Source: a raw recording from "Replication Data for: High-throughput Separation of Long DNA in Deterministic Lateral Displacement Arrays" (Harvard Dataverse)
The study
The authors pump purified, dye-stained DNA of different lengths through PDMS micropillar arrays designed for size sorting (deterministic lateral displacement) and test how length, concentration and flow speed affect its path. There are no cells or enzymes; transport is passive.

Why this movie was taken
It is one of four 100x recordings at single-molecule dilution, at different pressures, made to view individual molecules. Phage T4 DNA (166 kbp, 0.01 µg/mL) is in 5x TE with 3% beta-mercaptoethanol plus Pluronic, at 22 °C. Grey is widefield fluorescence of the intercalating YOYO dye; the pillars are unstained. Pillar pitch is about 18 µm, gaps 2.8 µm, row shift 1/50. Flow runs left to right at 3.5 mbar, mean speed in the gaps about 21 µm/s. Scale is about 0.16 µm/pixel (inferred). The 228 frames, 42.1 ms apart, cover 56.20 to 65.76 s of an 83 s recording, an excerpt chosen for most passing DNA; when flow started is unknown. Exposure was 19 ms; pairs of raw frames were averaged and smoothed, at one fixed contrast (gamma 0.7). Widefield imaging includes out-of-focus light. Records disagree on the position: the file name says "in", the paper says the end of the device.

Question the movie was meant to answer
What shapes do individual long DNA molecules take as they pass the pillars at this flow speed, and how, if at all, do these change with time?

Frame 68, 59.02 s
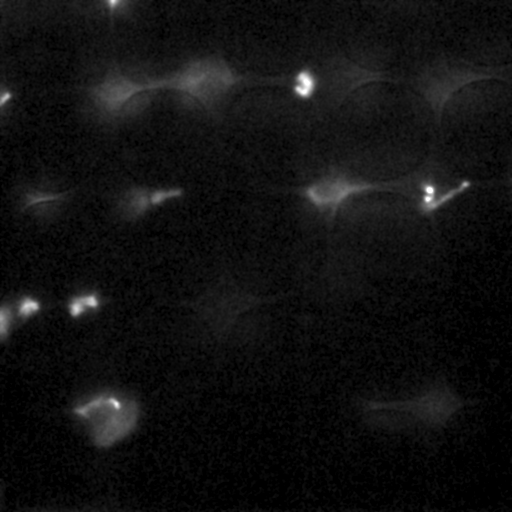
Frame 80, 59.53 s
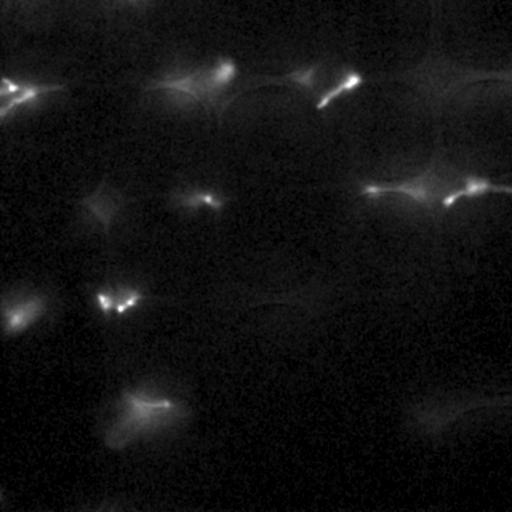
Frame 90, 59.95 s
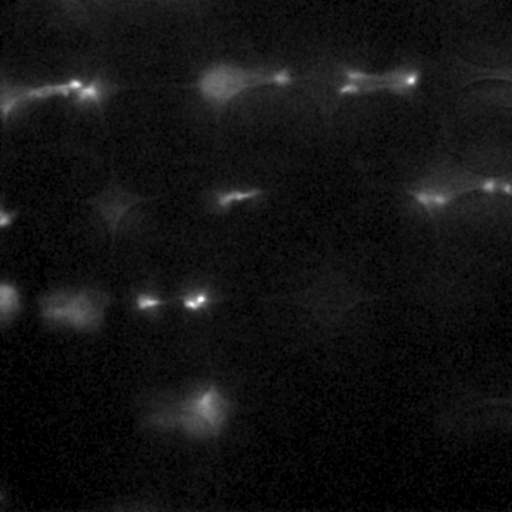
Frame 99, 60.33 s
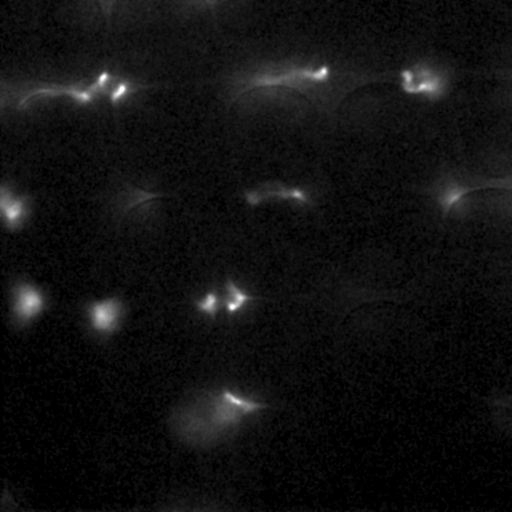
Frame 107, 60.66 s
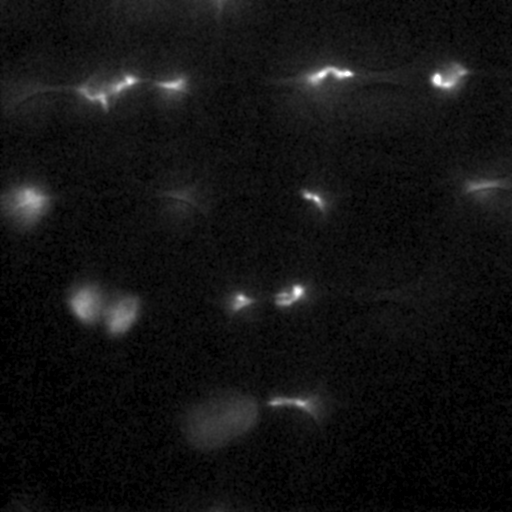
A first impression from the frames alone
The pair's spacing cycles between about 4 and 9 µm, but its time lag stays near 0.3 s. By eye on the contact sheets, the rear molecule reaches any given place about 0.25-0.35 s after the front one, over more than three pillar periods. The distance between them opens and closes each period. A constant lag with a cycling distance is what two passive objects on nearly the same flow path should do. Attraction or an elastic tether should distort the lag with position. Two independent molecules should also drift apart if their depths or lateral paths differ, so the long co-travel needs explaining. A faint line between them near 61.63-61.72 s leaves a thin bridge possible. The positions are seen; the absence of a force is inferred.

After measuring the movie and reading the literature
Two DNA blobs' spacing cycles with pillar flow
Two bright DNA blobs following each other through a pillar array bunch up where the flow is slow and spread out where it is fast, much as two passive floats would, but the rear one falls further behind in the last pillar period, when a faint DNA thread shows in the gap.

Two tests that the passive reading needs could not be run: there is no measured flow field or depth, and no bead pair to compare. What follows is therefore seen motion plus an inferred cause.

Two compact DNA bodies cross the third lane together for about 3.7 pillar periods. Their distance breathes between 3.2 and 9.5 um, with four maxima and three minima. The front body's speed swings between about 10 and 37 um/s once per pillar pitch. Entering a fast neck it runs ahead; in the slow pore the rear body catches up. A constant lag of 0.29 s reproduces the spacing with half the error of a constant distance.

The lag stays near 0.3 s in three of four periods (0.28, 0.25, 0.28 s), then climbs to 0.35-0.38 s. Six of six position definitions show the climb. By then the bodies' lateral positions have separated by about 2 um; that this causes the climb is inferred.

Long co-travel needs no special force to be common here: 9 of 16 same-lane track pairs, this one included, drift by at most about 0.1 s per period, and constant lag beat constant distance in 4 of 6 others. Against this, two of those six fail, and two other bodies in this lane need 1.23 and 2.23 s per period against 0.84-0.87 s for this pair, so a shared lane alone does not set the speed. Only 9% of random pairs in the movie match within 0.03 s. At 20 mbar one pair, far apart, is weak support.

A bridge was listed as a refuter, and a thread is there at one of four spacing maxima, in 7 of 7 frames 124-130. A body on one side of the same neck never gives such a line (0 of 52 frames), so it is DNA rather than pillar glint. At the other three maxima nothing is clear of halo, though frame averaging or defocus could hide a thread. It is strongest beside the rear body, which then unspools, suggesting a leading end drawn into the neck. But the two intensities trade off with a steady sum (r = -0.59, 6% variation), which favours a single molecule in two blobs, a state the authors describe. I put that at 30%; intensities depend on focus and pixel assignment, so genomes cannot be counted.

Neither averaging nor excerpting could create the spacing cycle, but the pair was selected for its co-travel. The passages of the source that I read do not report pair timing, and seven searches found none. What is new is one measured pair obeying elementary flow kinematics: real, with little surprise.

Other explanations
1) One T4 molecule in two blobs joined by a stretched segment (about 0.30). For: the thread in 7 of 7 frames 124-130 is not pillar glint (0 of 52 control frames above 0.015); intensities anticorrelate with a steady sum; the authors describe such blobs. Against: no thread clear of halo at 3 of 4 maxima, unless out of focus; the front alone matches several in-focus bodies (about 150-230); lag grew as the thread appeared.
2) Thread is the rear molecule's leading end drawn into the fast neck (part of the best explanation, inferred). For: ridge falls from 0.039 near the rear to 0.014 near the front; the rear body unspools forward at frames 131-137. Against: in frame 126 it looks continuous to the front body.
3) Attraction or hydrodynamic coupling between two molecules (about 0.05): lag does not shrink steadily; not excluded at the 0.02-0.04 s level.
4) Artefact (about 0.03): six position definitions agree; no two consecutive frames are identical; saturation is 0.02%. Averaging of raw frame pairs, 1 px smoothing and gamma cannot make a 3-9 um cycle, but may blur or hide a thin thread, and intensity sums depend on the fixed contrast. The excerpt was picked for most DNA and the pair for its co-travel, so its frequency is unknown. Widefield projection hides depth, so a same-depth path is assumed.

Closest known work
Nearest opened: PMC9611613, the source. Same: T4 DNA in this array, blobs joined by stretched segments. Differs: no pair kinematics in the passages read. Left as new: only the measured spacing and lag of one pair. Not opened, seen only in search output: PMC10893274, collective DNA waves at high concentration, not dilute pairs; PMC4985627, particles in a 3D obstacle array, not pairs. Seven searches found no pair lag in a pillar array. That passive tracers on one streamline of a steady flow keep a fixed lag is textbook kinematics (established knowledge).

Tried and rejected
Two-body tracking in frames 65-73 was contaminated by a third body at the left edge; rear positions through frame 74 were replaced by component centroids from a check. Genome counting by intensity failed: isolated bodies range from about 25 to 490 units with focus and overlap. Lane 3's diffuse/bright pair was followable over only 24 px (lag 0.54-0.60 s); the kymograph shows the bright one overtaking. Pillar glint as the thread was rejected. Only 1 frame of the thread (128) passes the strict fixed-window test with bodies both sides (0.026), the 8 other two-sided frames being at most 0.008, all of them from a different, later pair. No bead movies exist in the dataset list.

